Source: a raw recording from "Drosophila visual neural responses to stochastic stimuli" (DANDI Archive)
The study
The authors image neurons of the motion-detection circuit in the optic lobe of living fruit flies by two-photon microscopy while the flies view visual stimuli. They alter ion channel expression in single cell types to ask how the timing of the inputs to the direction-selective cells T4 and T5 sets the speed tuning of motion detection.

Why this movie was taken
It belongs to a set of Mi1 recordings (Mi1 is an excitatory medulla input to T4) from control flies and flies with different channel or receptor manipulations. This is a female with RNAi against a nicotinic acetylcholine receptor in Mi1. One grey panel shows GCaMP6f in Mi1, brighter when calcium rises. The clip lasts 59.69 s, 195 frames about 0.31 s apart, each the average of 4 raw frames (8327-9106 of 11576), so faster changes are blurred. Times assume 13 Hz; the file also says 3 Hz, taken to be an error. Stored frames appear already motion-corrected, which can leave black margins and jumps; 1 px smoothing, fixed contrast, enlarged 2x. Bleaching is not corrected. Scale, orientation and the stimulus during this clip are not recorded; horizontal stripes or uniform flicker are probably stray stimulus light. The clip was not chosen for its content and may be uneventful.

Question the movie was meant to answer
Does the calcium signal of Mi1 neurons with this receptor knocked down change over time during a session with visual stimuli, and if so where and how fast?

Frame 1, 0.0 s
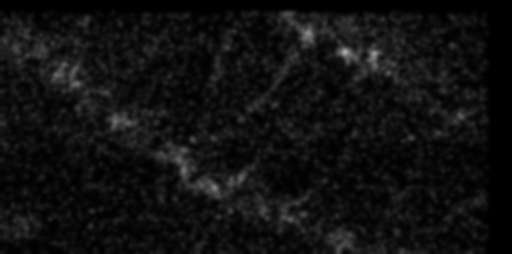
Mi1 neurons repeat once per column across the medulla, so each samples one small patch of the fly's visual field. From other work, each sends a thin neurite through the medulla with arbors mainly in layers M1, M5 and M9-10. Mi1 is an ON cell: light lowers glutamate release from the lamina neuron L1, which relieves inhibition of Mi1. Other routes must help, because ON responses survive loss of the glutamate receptor GluClα in single cell types downstream of L1 (PMC6845231), and GABAergic feedback from C2 weakens and sharpens Mi1 responses (PMC13211874). Cholinergic inputs, probably including L5, may add excitation. Depolarised Mi1 lets in calcium and releases acetylcholine onto T4 dendrites in M10, where its timing relative to other inputs helps set speed tuning. Knocking down a nicotinic receptor subunit tests how much cholinergic drive shapes Mi1's response; related subunits may compensate.

Here GCaMP6f picks out neighbouring Mi1 arbors as a string of separate patches along one oblique layer, with a second, shorter row of patches in another layer. Fine neurites run between the two rows, as expected for columnar cells cut partly along their length; which layers these are cannot be told. The arbors are only modestly brighter than a noisy background, so calcium is probably low or moderate, though brightness also depends on expression and focus. One frame cannot separate rest from response.

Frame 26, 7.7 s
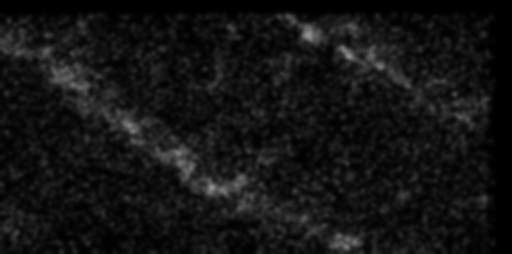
The Mi1 arbors probably go through one calcium bout of about 3.5 s that shifts between columns and then between layers. The long row is faint at 1.2 s. Three neighbouring arbors along its middle rise together at 3.1-4.0 s, to roughly three to six times their low level. By 4.9-5.8 s only the first of these stays high, while an arbor toward one end reaches its peak. The short row stays low through the first phase and peaks last, at 6.2 s, as the middle of the long row fades. All are down by 6.8 s and near their starting level at 7.7 s. Each Mi1 reads its own patch of visual field, so this order would fit light reaching columns at different moments, though spontaneous activity is possible.

Faint stripes of stray light run from about 0.9 to 5.8 s, so the display probably changed state; calcium builds while they last and falls soon after. A dip across the whole field at 4.3 s lasts one averaged frame and could be a slight movement in depth. However, each connecting neurite brightens with the arbor it joins, one at 4.0 s and another at 6.2 s, which favours calcium filling single cells over a shared loss of focus. Mi1 can therefore probably still signal despite the receptor knockdown, but without a control its strength cannot be judged.

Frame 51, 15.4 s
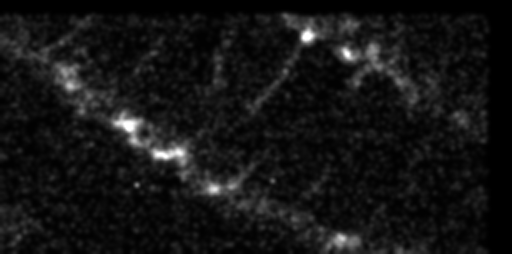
Mi1 calcium probably rises in a second, stronger bout that comes in waves and engages columns unevenly. Both rows sink to a low by 10.2-10.5 s. The long row climbs from 11.1 s to a peak at 12.6 s in two neighbouring arbors midway along it, the next arbor beyond them and one at the row's far end. All four lose more than half of that signal by 13.5 s. The far-end arbor is back at 13.8 s, and the middle pair is strong at 14.5 s and again at 15.4 s, while the arbor beyond the pair recovers only partly. Such different time courses would fit each Mi1 reading its own patch of a changing scene, with calcium clearing between bouts of depolarisation.

The stray-light stripes return at about 10.8 s, as the row begins to climb, so this bout may be locked to the display as the first may have been; two cycles are too few to exclude spontaneous activity. At 15.4 s a short-row arbor shines together with the neurite leaving it, whereas at 12.6 s the clear neurite was the one joining the then-bright arbor beyond the middle pair. Neurites thus follow their own arbors, which favours calcium over depth movement alone. If so, the knockdown leaves Mi1 able to produce repeated signals, perhaps through relief from inhibition or remaining receptors.

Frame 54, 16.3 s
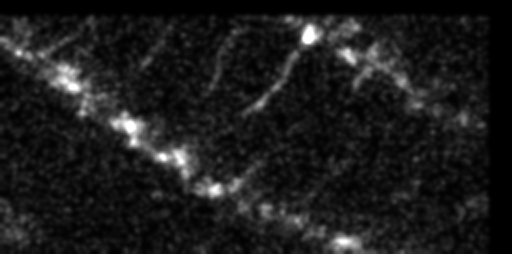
Calcium probably stays raised in the middle Mi1 arbors while neighbours toward one end of the long row join in. The middle pair keeps its brightness across this second, though the lower of the two breaks from a continuous band into two spots. The separate arbor toward that end climbs at every step and about doubles, and the stretch of layer beyond it appears only in the last 0.6 s. This staggered recruitment would fit columns seeing light change at different moments, but four noisy frames cannot establish a travelling stimulus.

The bright short-row arbor grows by nearly half, and its neurite doubles along its length. Depolarisation spreads easily through such a small neuron, so calcium could rise in both parts together. A slight change in depth may add to this, because the neurite joining another long-row arbor brightens and then fades while that arbor holds, and a curved one shifts. The steadier middle arbors argue against a simple overall brightening.

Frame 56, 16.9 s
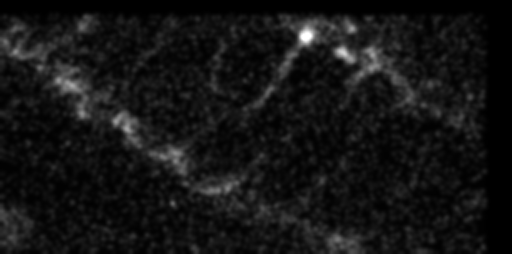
Mi1 arbors of the long row lose about half of their signal together, ending the raised state in the middle columns. Most hold through 16.6 s, although the arbors toward the far end are already fading, and then the whole row dims within the next averaged frame. If this is calcium, a shared drop would fit many columns losing excitatory drive or being inhibited again, through L1 as light dims or through GABAergic feedback. Extrusion and buffering would then clear calcium, and GCaMP6f can report a fall about this fast. The drop comes about a second after the stray-light stripes vanish, as the first bout's end did, so it may follow the display.

Most short-row arbors also fall by about a third to more than half, and the main neurite halves. Only the brightest short-row arbor holds, losing about a sixth, and it fills the contrast range before the drop, which hides part of its fall. The exception is therefore one arbor and not a whole layer. Movement in depth may add to the drop, because a neurite now shows a hooked end and a compact long-row arbor becomes a smooth crescent. The fall is weak evidence about how the receptor knockdown affects decay.

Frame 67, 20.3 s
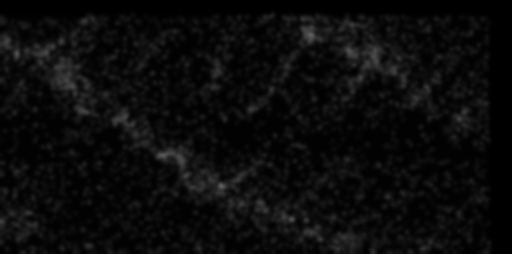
Calcium probably stays raised in the leading short-row Mi1 arbor for about 2.5 s after the long row has fallen, before both layers reach one of their lowest levels so far. That arbor remains strong at 17.2 s, weakens to just over half its peak by 18.5 s and recovers by 19.1-19.4 s with its short-row neighbour, while the middle long-row arbors stay low or moderate. At 19.1 s the compact arbor at the far end of the long row also stands out. The leader halves by 19.7 s and is near its low at 20.3 s. Depolarisation ending later in that neuron, or slower calcium clearance there, would fit.

The stray-light stripes are absent through most of this stretch, as during the earlier low near 10 s, so the loss of signal may follow a change in the display and a return of inhibition. The branched short-row arbor keeps its shape at 19.7 s while dim, which favours falling calcium over a pure loss of focus. The background between the layers also darkens, but the arbors fall far more than it does, so less stray light cannot explain the drop. This is not yet evidence of lasting rundown.

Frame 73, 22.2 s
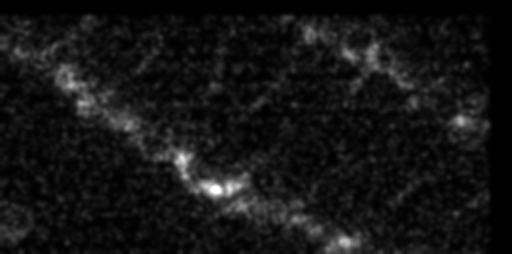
Mi1 calcium probably climbs again in many columns, led by the long-row arbor just beyond the earlier middle pair, which reaches its highest level so far. After the low at 20.6 s, this lower middle arbor and the one at the row's far end begin to brighten by 20.9 s and are strong by 21.2 s, when the upper middle arbor joins. The other member of the earlier pair rises only by 21.5 s and the columns toward the opposite end by 22.2 s, none of them near their earlier peaks. After a small dip at 21.8 s the lower middle arbor peaks at 22.2 s. This spread from column to column over more than a second would fit light changing at different moments across the visual field, with inhibition lifted in each column in turn.

The stray-light stripes return at about 20.6 s, just before the climb, for the third time about 10 s apart. That strengthens the case that these bouts follow the display, though spontaneous activity is not excluded. The neurite joining the lower middle arbor brightens with it, while the main short-row neurite stays faint, which argues against a shared change of focus. In the short row only the arbor at its far end rises strongly. The recovery argues against rundown at 20.3 s.

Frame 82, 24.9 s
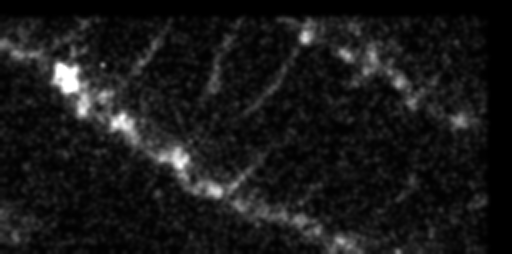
Mi1 calcium probably recovers in the middle columns and then shifts to one end of the long row, where an arbor becomes the brightest cell part seen so far. The lower middle arbor loses its 22.2 s peak by 22.8 s but is back at the same level at 23.7 s, when the upper middle arbor and its neighbour also brighten and the leading short-row arbor rises with its neurite. The end arbor is dim until 23.4 s. It climbs from 23.7 s, is strong by 24.3 s and fills the contrast range at 24.9 s, hiding its true peak. Its neighbours as far as the upper middle arbor follow in the last 0.3 s, while the lower middle arbor, its second peak over, stays moderate.

A build-up over about 1.5 s suggests sustained or repeated depolarisation, as if light increased in that part of the visual field. The connecting neurites nearest the end arbor strengthen as it rises, while the one joining the lower middle arbor fades from 23.7 s along with it, so each follows its own part of the row. That fits calcium better than a shared change in depth, and the background stays dark, arguing against stray light. Receptor knockdown therefore probably leaves strong local Mi1 signals possible.

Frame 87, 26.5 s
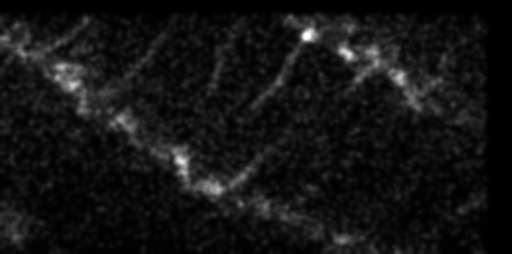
Calcium probably stays high in the long-row Mi1 arbors for almost another second, spreads back to the middle columns, then falls across the row. The middle pair and the neurite joining it brighten by 25.2 s while the end arbor remains strong. After a shared dip at 25.5 s, all are bright again at 25.8 s, then lose more than half of that signal by 26.5 s, the lower middle arbor last. The stray-light stripes vanish at about 25.8 s, so this fall follows a change in the display as the 16.9 s fall did. It would fit inhibition returning over many columns, from L1 or GABAergic feedback, followed by calcium clearance at a rate GCaMP6f can follow.

The 25.5 s dip is less certain, because the short row's branched arbor sharpens just as its brightest spot fades, suggesting movement in depth. That spot then recovers and stays bright through the long-row fall, with its immediate neighbour, while the branched arbor and those beyond it fall with the long row. The difference is therefore between arbors and not between whole layers. Later depolarisation or slower clearance in those cells, or a tilt in focus, could explain it, leaving any effect of the receptor knockdown on decay unresolved.

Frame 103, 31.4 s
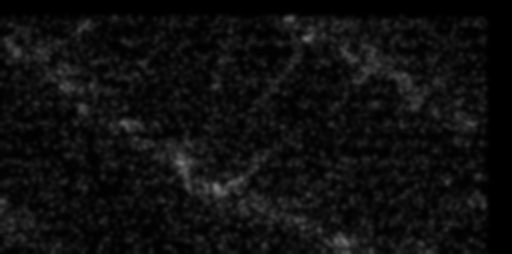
Mi1 calcium probably declines through a series of shorter rises and sinks to one of its lowest levels so far. The 26.5 s fall was not the end of that bout: most of the long row rises again at 27.4 s, led by the lower middle arbor, and at 28.3 s the two leading short-row arbors rise with the middle of the long row, before both layers dim by 28.9 s. After about a second of low signal, the leading short-row arbor with its neurite flares at 30.5 s and the middle long-row arbors reach about half their earlier peaks. Most of this is gone one averaged frame later, and both layers are very low at 31.4 s.

The end arbor that dominated at 24.9 s barely joins the 30.5 s rise, so different columns lead different bouts, as local light changes or spontaneous activity could produce. So short a rise could be a burst of depolarisation cleared quickly, or partly a movement in depth. Stray-light stripes return from about 30.8 s and would not by themselves dim the arbors. Lost focus may deepen the fall, since the branched arbor blurs, but the curved long-row neurite remains visible. The repeated recoveries argue against steady rundown.

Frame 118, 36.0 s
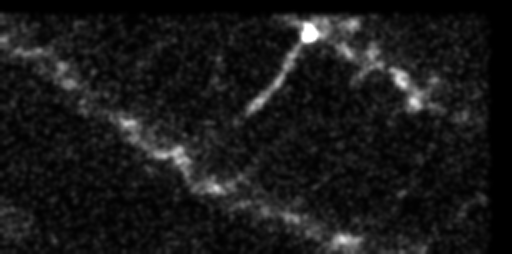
Calcium probably builds up again over about two seconds, and this time a short-row Mi1 arbor and its neurite lead. Both layers stay low through 32.9 s. The long row recovers modestly by 33.8 s. The short-row arbor then triples within one averaged frame at 34.2 s, eases, and climbs from 35.1 s to fill the contrast range by 36.0 s, with its neurite rising alongside. Two outer short-row arbors build up over the same time, and long-row arbors join mainly at 36.0 s, including the one at the far end. A joint rise would fit one small neuron depolarising throughout, as prolonged relief from inhibition or repeated light increases could produce. As in earlier cycles, calcium builds toward the end of a period with stray-light stripes, here from about 30.8 to 35.4 s.

The curved neurite beside the lower middle long-row arbor fades at 35.4 s as that arbor dims, while the short-row neurite strengthens, so each neurite follows its own cell. Between 35.1 and 35.7 s the branched arbor changes little while arbors on either side brighten and the background stays dark, favouring local calcium change over focus. Receptor knockdown therefore probably still permits strong signals in this layer too, but whether they are weaker or slower than normal needs control flies.

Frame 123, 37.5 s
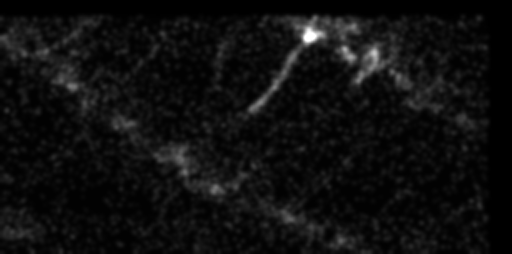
Mi1 calcium probably declines column by column after the 36.0 s bout, more gradually than in the abrupt falls seen earlier. The arbor at the far end of the long row loses about half of its signal by 36.3 s, while the middle arbors fade over the full 1.5 s. In the short row, the two arbors beyond the branched one dim steadily to about a third or less by 37.5 s. The branched arbor and its neighbour do the opposite at first, brightening by about half or a quarter to peak at 36.6-36.9 s. The leading arbor and its neurite hold until 36.9 s, with the arbor saturated, and then drop by about a quarter to a third. Depolarisation ending at different times across columns, or calcium clearing slowly after a strong response, would fit.

The branched arbor changes outline by 37.5 s, so depth may shift, but opposite trends in neighbouring arbors are hard to explain that way. As after earlier bouts, the decline falls in a period without stray-light stripes. Whether the receptor knockdown prolongs the signal cannot be judged without control flies and stimulus timing.

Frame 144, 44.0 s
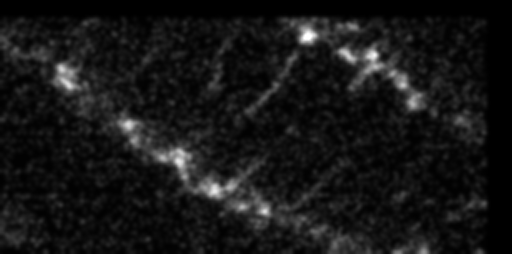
Mi1 calcium probably finishes its decline, rises modestly, falls again, and then climbs in more columns at once than in most earlier bouts. The long row is low by 38.8 s, but the short-row arbor that led the last bout is still strong at 38.5 s and clears only by 39.1 s, about 2 s after it began to fall. A moderate rise at 40.3-40.6 s is mostly gone by 41.5 s, although the lower middle arbor and its neurite stay modestly raised. At 43.1 s the upper middle long-row arbor and its neighbour away from the lower middle one lead, and the leading short-row arbors follow by 43.4-43.7 s. By 44.0 s the lower middle arbor, those beyond it, a separate one toward the opposite end and the outer short-row arbors have joined. This order would fit light changing at different times across the visual field and relieving inhibition column by column.

Stray-light stripes are back from about 40.9 s, so calcium again builds a few seconds into a striped period. Other neurites sharpen, so depth may contribute, but the leaders change from frame to frame. The broad recovery after 39.1 s again argues against rundown with the receptor knocked down.

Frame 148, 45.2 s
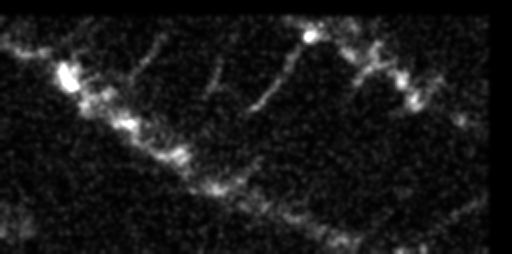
Mi1 calcium probably dips briefly across the long row, then rebounds mainly in the columns toward one end. The arbors beyond the lower middle one lose signal first, by 44.3 s, and nearly the whole row is dim at 44.6 s. The separate arbor that joined at 44.0 s then leads the recovery by 44.9 s and saturates by 45.2 s, as the stretch between it and the upper middle arbor fills in. The lower middle arbor regains only part of its signal and those beyond it stay diffuse. This would fit inhibition briefly returning over many columns, then lifting most strongly where local light increases, though spontaneous activity is possible.

The leading short-row arbor loses only about a quarter through the dip and the outermost ones keep or gain signal, but its neighbour and the branched arbor dim with the long row, so neurons and not whole layers differ. Fine neurites fade at 44.6 s and sharpen by 45.2 s, so depth movement may explain part of the dip and rebound, but less easily the one-sided recovery. Strong local signalling with the receptor knocked down therefore remains likely late in the clip.

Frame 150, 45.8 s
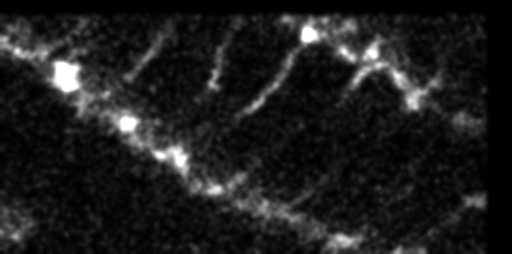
Calcium probably stays high in the separate Mi1 arbor that led the rebound, and then reaches one of the clip's strongest levels so far across nearly all arbors of both layers. At 45.5 s that arbor resolves into two lobes, with less saturated area and most other long-row columns flat or dimmer, while the short-row arbors near the leader gain. By 45.8 s it saturates as one broad patch, the next strong arbor along condenses into a bright compact spot, and the upper middle arbor strengthens. The far end and the stretch beyond the lower middle arbor brighten too, while the part just beside the leading arbor regains only some of its earlier signal. Shared relief from inhibition late in a striped period, as at 16.3 and 25.8 s, would fit, with differences between columns set by local light.

A field-wide gain in one averaged frame could also include depth movement: several connecting neurites lengthen and sharpen together, and the short row's branched arbor becomes a smooth arch. The background between the layers does not brighten, so stray light is not the cause. Saturation hides the leading arbor's true change, so this supports strong signalling with the receptor knocked down better than it measures a new response.

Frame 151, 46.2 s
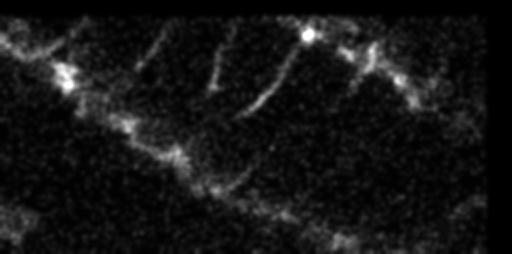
Mi1 calcium probably drops across both layers, ending the 45.8 s peak within one averaged frame of about 0.3 s. The long row loses about 40 percent of its signal: the separate arbor that led the rebound loses most of its saturated area but remains the row's brightest, its compact neighbour spreads into a dim, branched patch, and both middle arbors fade. A shared fall would fit inhibition returning over many columns, with calcium then cleared about as fast as GCaMP6f can report. It comes as the stray-light stripes vanish, like the falls near 16.9 and 26.2 s, so a change in the display is a likely trigger.

The short row falls less on average, by about 30 percent, but its arbors differ: the leader and its neurite lose about a fifth, with saturation hiding part of this, while an outer arbor loses nearly half. Depth movement is a strong alternative for part of the step, because the branched arbor changes from a smooth arch back to a forked shape and curved neurites appear beside the long row's end and lower middle arbors. This step cannot show whether receptor knockdown alters decay.

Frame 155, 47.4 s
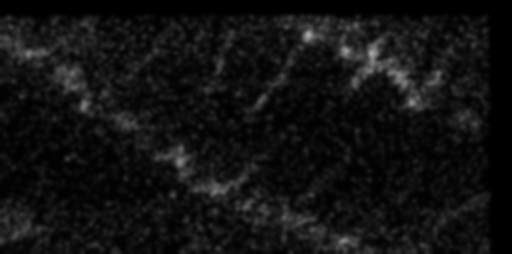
Mi1 calcium probably makes one more brief rise in several columns, then falls in both layers to a low level. The long row dims slightly further by 46.5 s, but at 46.8 s both middle arbors exceed their 46.2 s brightness, the separate arbor partly recovers and the short row's branched arbor and its neighbours strengthen to near their 45.8 s levels. The 46.2 s fall was therefore only a step in the bout's end. Most of the long-row signal goes by 47.1 s and more by 47.4 s, as would fit inhibition returning over many columns and calcium then clearing, here without stray-light stripes as in earlier declines.

The leading short-row arbor, strong until 46.8 s and still raised at 47.1 s, now fades with its neurite, so its persistence is a delay of about a second and not a lasting difference. The branched arbor keeps its outline and stays moderately bright, which argues against a complete loss of focus, although several connecting neurites fade too. After one such fall, neither rundown nor altered decay from the receptor knockdown can be inferred.

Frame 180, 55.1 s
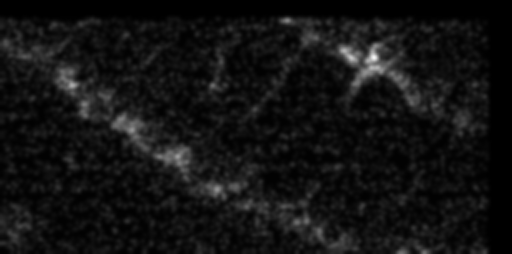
Mi1 calcium probably rises in another bout, clears to one of its lowest levels for about two seconds, then recovers with different arbors leading. By 47.7-48.0 s both layers are brighter and the leading short-row arbor and its neurite are strong. After a one-frame dip at 48.3 s that arbor recovers and stays high to 50.2 s, when the lower middle long-row arbor peaks. Both layers are dim by 51.1 s and stay at their floor from 51.4 to 53.5 s. Relief from inhibition and its return across many columns would fit. This bout falls in a stripe-free period, so not all signal comes with the stripes.

After a slight rise at 53.8 s, the branched short-row arbor and its neighbour brighten strongly by 55.1 s while the former leader stays dim, and the long row recovers moderately. Stray-light stripes are back from about 51.1 s, so the recovery again comes late in a striped period, as expected if the display drives it. The background remains dark, so stray light cannot account for the rise. The branched arbor resembles its outline at 45.8 s, so depth may contribute to which arbor stands out. Repeated recovery still argues against steady rundown with the receptor knocked down.

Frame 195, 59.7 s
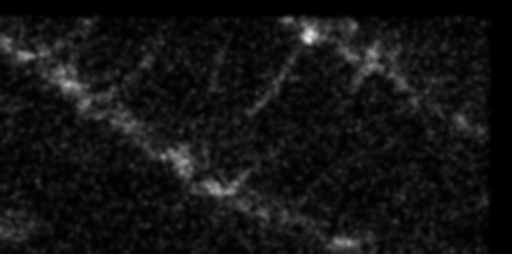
Mi1 calcium probably falls, recovers modestly and fluctuates, and a further rise is under way when the clip ends. The branched short-row arbor and the long row dim by 56.0 s, and both layers are somewhat brighter at 56.6-57.8 s. The former leading short-row arbor doubles at 56.6 s and stays moderately raised, even at 59.1 s when most arbors are low. It then rises strongly by 59.4-59.7 s with some gain in its neurite, while the long row rises modestly, mostly in its middle. Inhibition lifting and returning over many columns would fit.

When that leader returned at 56.6-56.9 s, the branched arbor regained nearly all of its 55.1 s brightness while changing from arch to fork. Depth may therefore alter outlines, but it did not simply trade one arbor for the other. At 59.7 s the branched arbor is only about half as bright while the leader is stronger, so the two cells probably carry separate calcium signals.

Overall, signals change within about 0.3-2 s and differ between columns, with a main peak late in or just after each striped period about every 10 s and no steady rundown. These last long-row rises are modest, but focus and the unidentified stimulus prevent reading that as decline or as an effect of the receptor knockdown.

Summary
Mi1 neurons repeat column by column, each reading a small patch of visual field. In other work, light relieves their inhibition from L1, GABAergic C2 feedback sharpens their response (PMC13211874), and Mi1 excites T4. Here Mi1 arbors in two layers, joined by fine neurites, probably went through repeated calcium bouts. Long-row activity peaked at about 4, 16, 26, 36, 46 and 55 s and the short row at similar or slightly later times, with lows near 10.2, 20.3, 31.4, 39.1 and 51.4-53.5 s. Middle columns led at 12.6-15.4 s and 22.2-23.7 s, a column toward one end at 24.9 and 45.2-45.8 s, and a short-row arbor with its neurite at 36.0 s. Faint stray-light stripes came and went about every 5 s, and in each 10 s cycle both layers were brighter in the later half of the striped period than in the earlier half. The display therefore probably drives much of the activity, though smaller bouts also occur without stripes.

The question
Partly answered. The Mi1 signal changes over time: arbors in both layers rise over about 0.3-2 s and fall within about 0.3-2 s, on a cycle of about 10 s. Compare the low frames at 20.3 and 31.4 s with the peak at 45.8 s. Changes are strongest in particular long-row columns and in one short-row arbor with its neurite. There is no steady rundown, because the low level stays the same and strong signals return. Frame averaging, saturation and small depth shifts limit timing and amplitudes. The stripes show when the display changed but not which state was brighter, so ON responses cannot be proved. In one control clip Mi1 also follows a 10 s cycle but varies much less; it is far brighter and its stimulus is unknown, while clips from two other knockdown flies and two potassium-channel flies vary about as much as this one. No effect of receptor knockdown can be inferred.

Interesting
1. Calcium builds late in each striped period and falls after it. Changing light, slow recovery from adaptation or feedback inhibition could cause this. Moderate confidence in the timing, low in the cause. Aligning the full recording to the stimulus log, with a dark period, would test it.

2. One short-row arbor with its neurite outlasts the long row (16.9-19.4 and 36.0-38.5 s), while several of its neighbours fall with the long row. It could differ in input, knockdown or calcium clearance. Moderate confidence. Imaging both arbors of that traced cell in three dimensions, with a calcium-insensitive red marker, would test this.

3. Different columns lead different bouts, and the lower middle column follows the 10 s cycle only weakly. Each of the two clearest neurites brightens with its own arbor and hardly with the other, which favours single-cell calcium over depth movement, although one-frame steps across the field (4.3, 45.8 s) may be movement. Local light or uneven knockdown could explain the pattern. Mapping receptive fields, then repeating identical stimuli in knockdown and control flies, would separate these.

